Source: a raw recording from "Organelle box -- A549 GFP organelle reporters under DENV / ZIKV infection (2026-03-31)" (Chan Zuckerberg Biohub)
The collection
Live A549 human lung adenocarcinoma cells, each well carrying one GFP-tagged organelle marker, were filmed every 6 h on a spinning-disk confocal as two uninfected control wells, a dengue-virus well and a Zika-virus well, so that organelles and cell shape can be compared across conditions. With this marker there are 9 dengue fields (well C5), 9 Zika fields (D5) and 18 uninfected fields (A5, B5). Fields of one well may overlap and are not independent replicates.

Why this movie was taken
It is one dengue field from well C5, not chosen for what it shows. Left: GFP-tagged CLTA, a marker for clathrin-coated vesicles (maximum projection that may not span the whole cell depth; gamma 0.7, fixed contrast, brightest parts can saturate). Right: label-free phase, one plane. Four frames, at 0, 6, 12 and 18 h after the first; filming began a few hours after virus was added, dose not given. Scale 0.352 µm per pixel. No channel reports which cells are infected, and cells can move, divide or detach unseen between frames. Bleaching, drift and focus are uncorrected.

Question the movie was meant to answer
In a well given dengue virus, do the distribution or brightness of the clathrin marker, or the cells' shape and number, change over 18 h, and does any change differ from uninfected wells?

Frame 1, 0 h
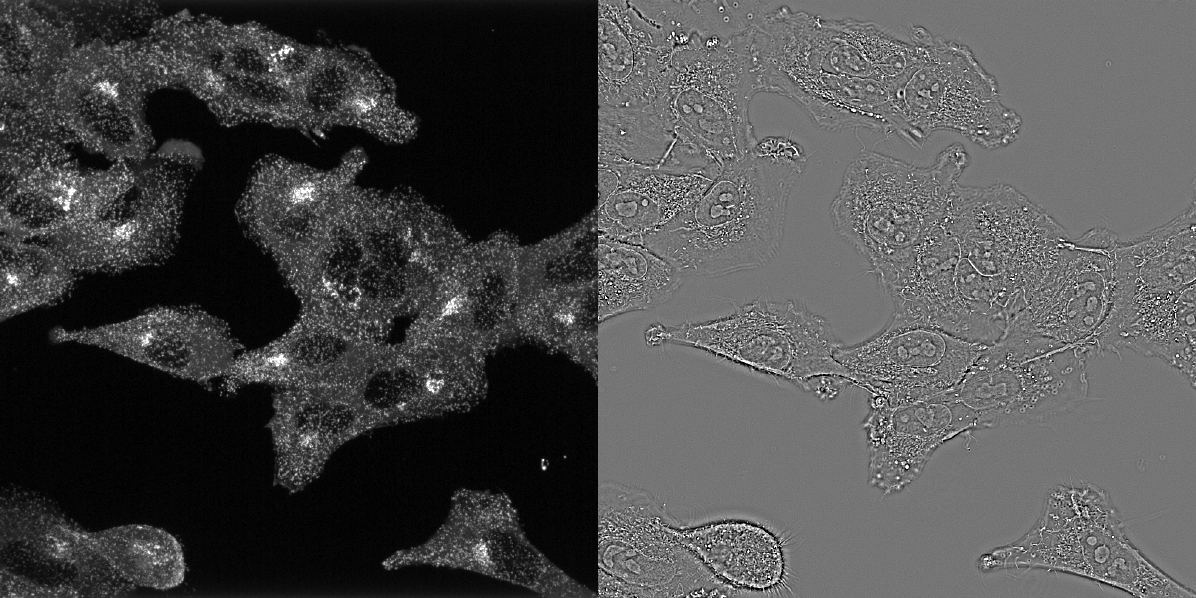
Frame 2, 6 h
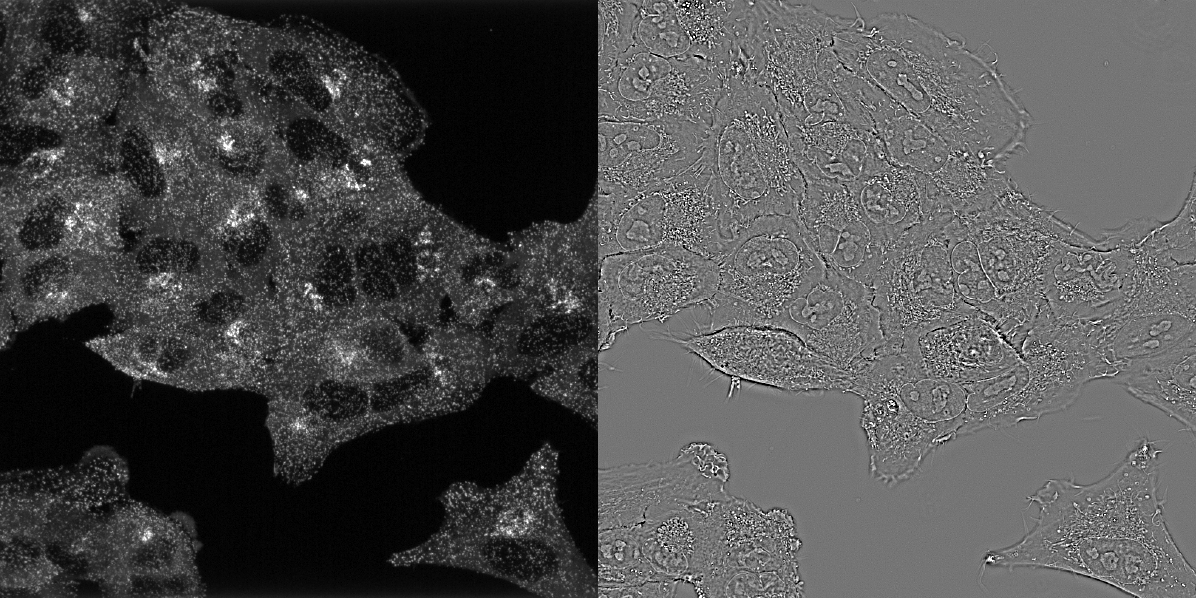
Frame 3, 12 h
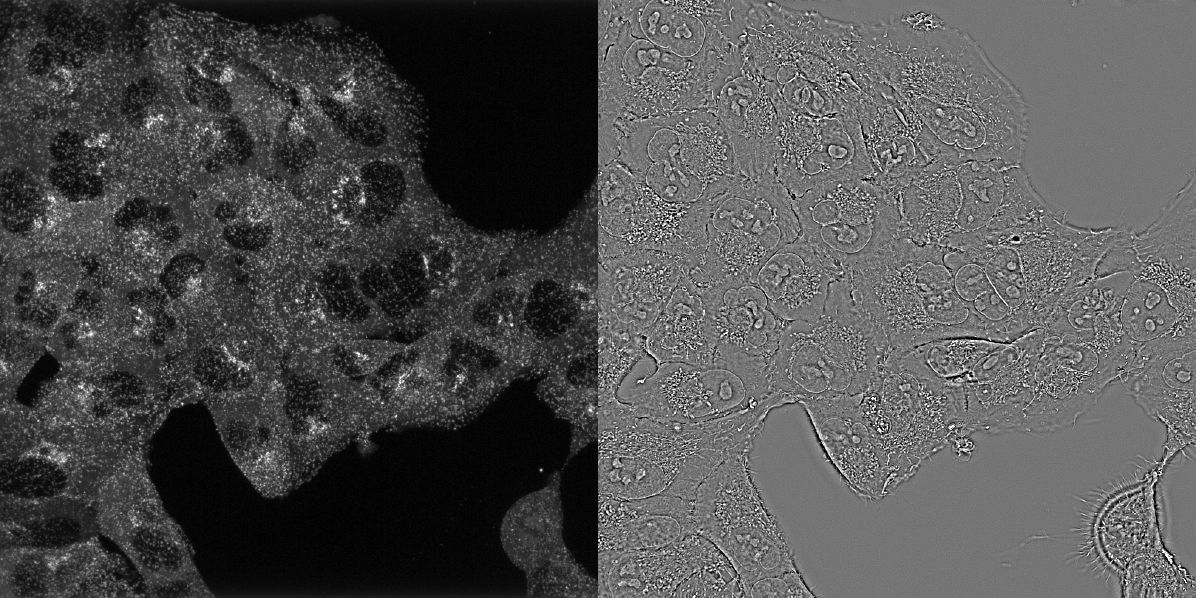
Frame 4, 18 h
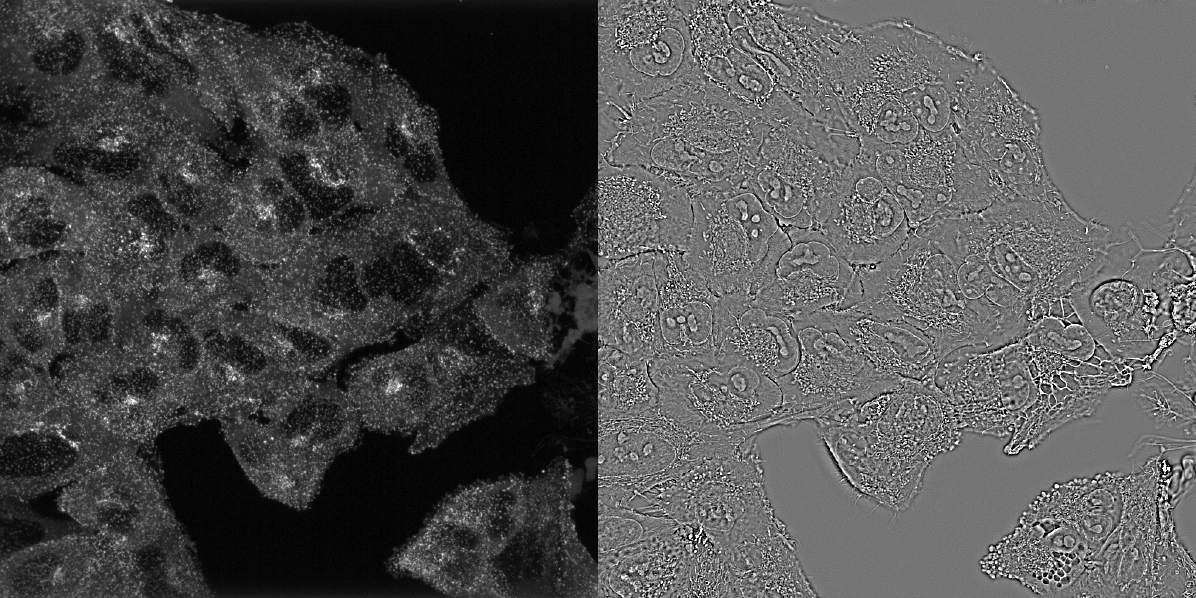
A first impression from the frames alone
Cells packed with large vacuoles keep abundant clathrin puncta. Frames: phase shows crowded, round, sharply bounded compartments in these cells, absent in the same regions at 12 h, yet CLTA still marks many puncta. Earlier comparison found such cells in two of three dengue fields and none of three uninfected ones. Inference: coat assembly survives although another membrane system swells. Swollen endosomes, macropinosomes or dilated ER would all fit, from infection or from stress near a dying cell. The vacuole appearance could also include surface blebs in the thicker cell.

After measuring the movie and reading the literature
Foamy cells still carry many clathrin dots
In one dengue-treated well, three cells had filled with clear bubbles by the last time point, and all three still showed about as many clathrin dots per area as ordinary neighbours, although the dots may lie on the cell surface and nothing shows which cells were infected.

What cannot be tested comes first. No channel marks infection, ER or endosomes, there is no z-stack, and frames are 6 h apart. So the cause, the membrane involved and the working of the clathrin coat are all open.

At 18 h two cells of this dengue field are foamy. One, in the lower-right group, has about twenty dark, round, bright-walled compartments beside its nucleus. The other, at the torn right edge of the sheet, is filled by a polygonal foam around an intact nucleus. The same places lacked it earlier, though the lower-right cell cannot be followed back. The first reader's bleb warning is half right: beads on that cell's outer edge are bright and outside, while the compartments are dark and inside.

The clathrin part largely holds. In 3 of 3 foamy cells, including one in DENV_1, puncta density (0.160, 0.171, 0.175 per µm²) lies within the range of other cells in the same frame, whose median is about 0.168, and within that of uninfected fields. Deleting a quarter of the puncta from the pictures pushes each value below the reference range, so the count can detect such a loss. Three results speak against calling the cells unchanged. All have lower mean GFP, most strongly the edge cell. The lower-right cell has about 26% fewer bright puncta, at the 7th percentile. And puncta are sparser over the vacuoles, clearly in DENV_1 and weakly in the other two.

Projection could produce part of this. GFP is a maximum projection and phase a single plane, so surface pits above or below a vacuole count as puncta; faint peaks also appear over mostly nuclear areas. The pictures show dots present, not coats assembling.

The foam occurs in DENV_1 without a dying neighbour, but not in DENV_5 or in two uninfected fields. A Zika cell has two large vacuoles and a control cell small ones. Three cells from one well do not establish a dengue effect.

The best reading is a rare late swelling of an internal membrane system, perhaps ER as reported for Zika (PMC6971992). Macropinosome swelling, seen in A549 after a drug (PMC9267113), is the main rival. Vacuolation after dengue exposure is in print for blood cells (PMC8121593). What may be new is only the puncta count in such cells. The SEC61B and EEA1 wells named in the record could identify the foam walls, and counting all 36 CLTA fields would test the dengue link.

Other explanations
1. Macropinosome or endosome swelling, about 0.35 for identity. For: clear round compartments; A549 does this after a drug (PMC9267113). Against: nothing here tests it.
2. General late stress or a dying neighbour rather than infection, about 0.4 for cause. For: the DENV_8 cells lie beside retracting cells or debris. Against: the DENV_1 cell has no debris next to it at 12 or 18 h; dying cells in UN1_3 and ZIKV_5 have no foamy neighbour.
3. Chance difference between wells, open. By eye roughly 120 cells in three dengue fields at 18 h contain 3 foamy cells, and roughly 75 control cells contain none; such numbers cannot separate the groups. Cell totals are estimates, not counts.
4. Surface blebs only, under 0.1. Beads are bright and at the edge, and edge beads occur in control UN2_6 too; the compartments are dark and internal.
5. Lipid droplets, under 0.05: they should be bright in phase (established knowledge).
6. Phase reconstruction or focus artefact, under 0.05 for the foam: neighbours in the same frame look normal. GFP depletion at the same pixels supports this firmly only in DENV_1.

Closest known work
Nearest that I opened: PMC6971992 (passages), a review citing Monel et al. 2017: Zika causes extensive ER-derived vacuoles and paraptosis-like death, by time-lapse and EM. Same: late foamy cytoplasm in a flavivirus culture. Differs: Zika; no clathrin in the passages read. Left as new: only the puncta count in such cells, in a dengue well, n=3. My attempt to open Monel failed, so whether it tested dengue is unchecked.
PMC8121593 (passages): dengue exposure vacuolates blood mononuclear cells at 24 h (82.5% vs 24.1%), tied to TNF-alpha; different cells, no clathrin in the passages read.
PMC9267113 (passages): drug-induced macropinocytic vacuoles in A549; no virus.
PMC4329815 (passages): methuosis review.
PMC9640912 (opened): live ER imaging in dengue infection; no match for vacuol, dilat or swell.
PMC2592694 (passages): dengue joins pre-existing clathrin pits on entry; no late vacuolation in the passages read.

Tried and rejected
Automatic vacuole counting in all 24 frames: granular texture and debris give false positives, so not used for frequencies. Clear loss of puncta: not found at four thresholds, with a sensitivity test showing that a 25% loss would be seen at the lowest; a modest loss of bright puncta in the lower-right cell is not excluded. Bleb-only reading: rejected. Tracing the lower-right cell back: impossible at 6 h spacing. Milder cases outside dengue: small dark vesicles in a UN1_3 cell and two large vacuoles in a ZIKV_5 cell, so vacuoles as such are not dengue-specific.

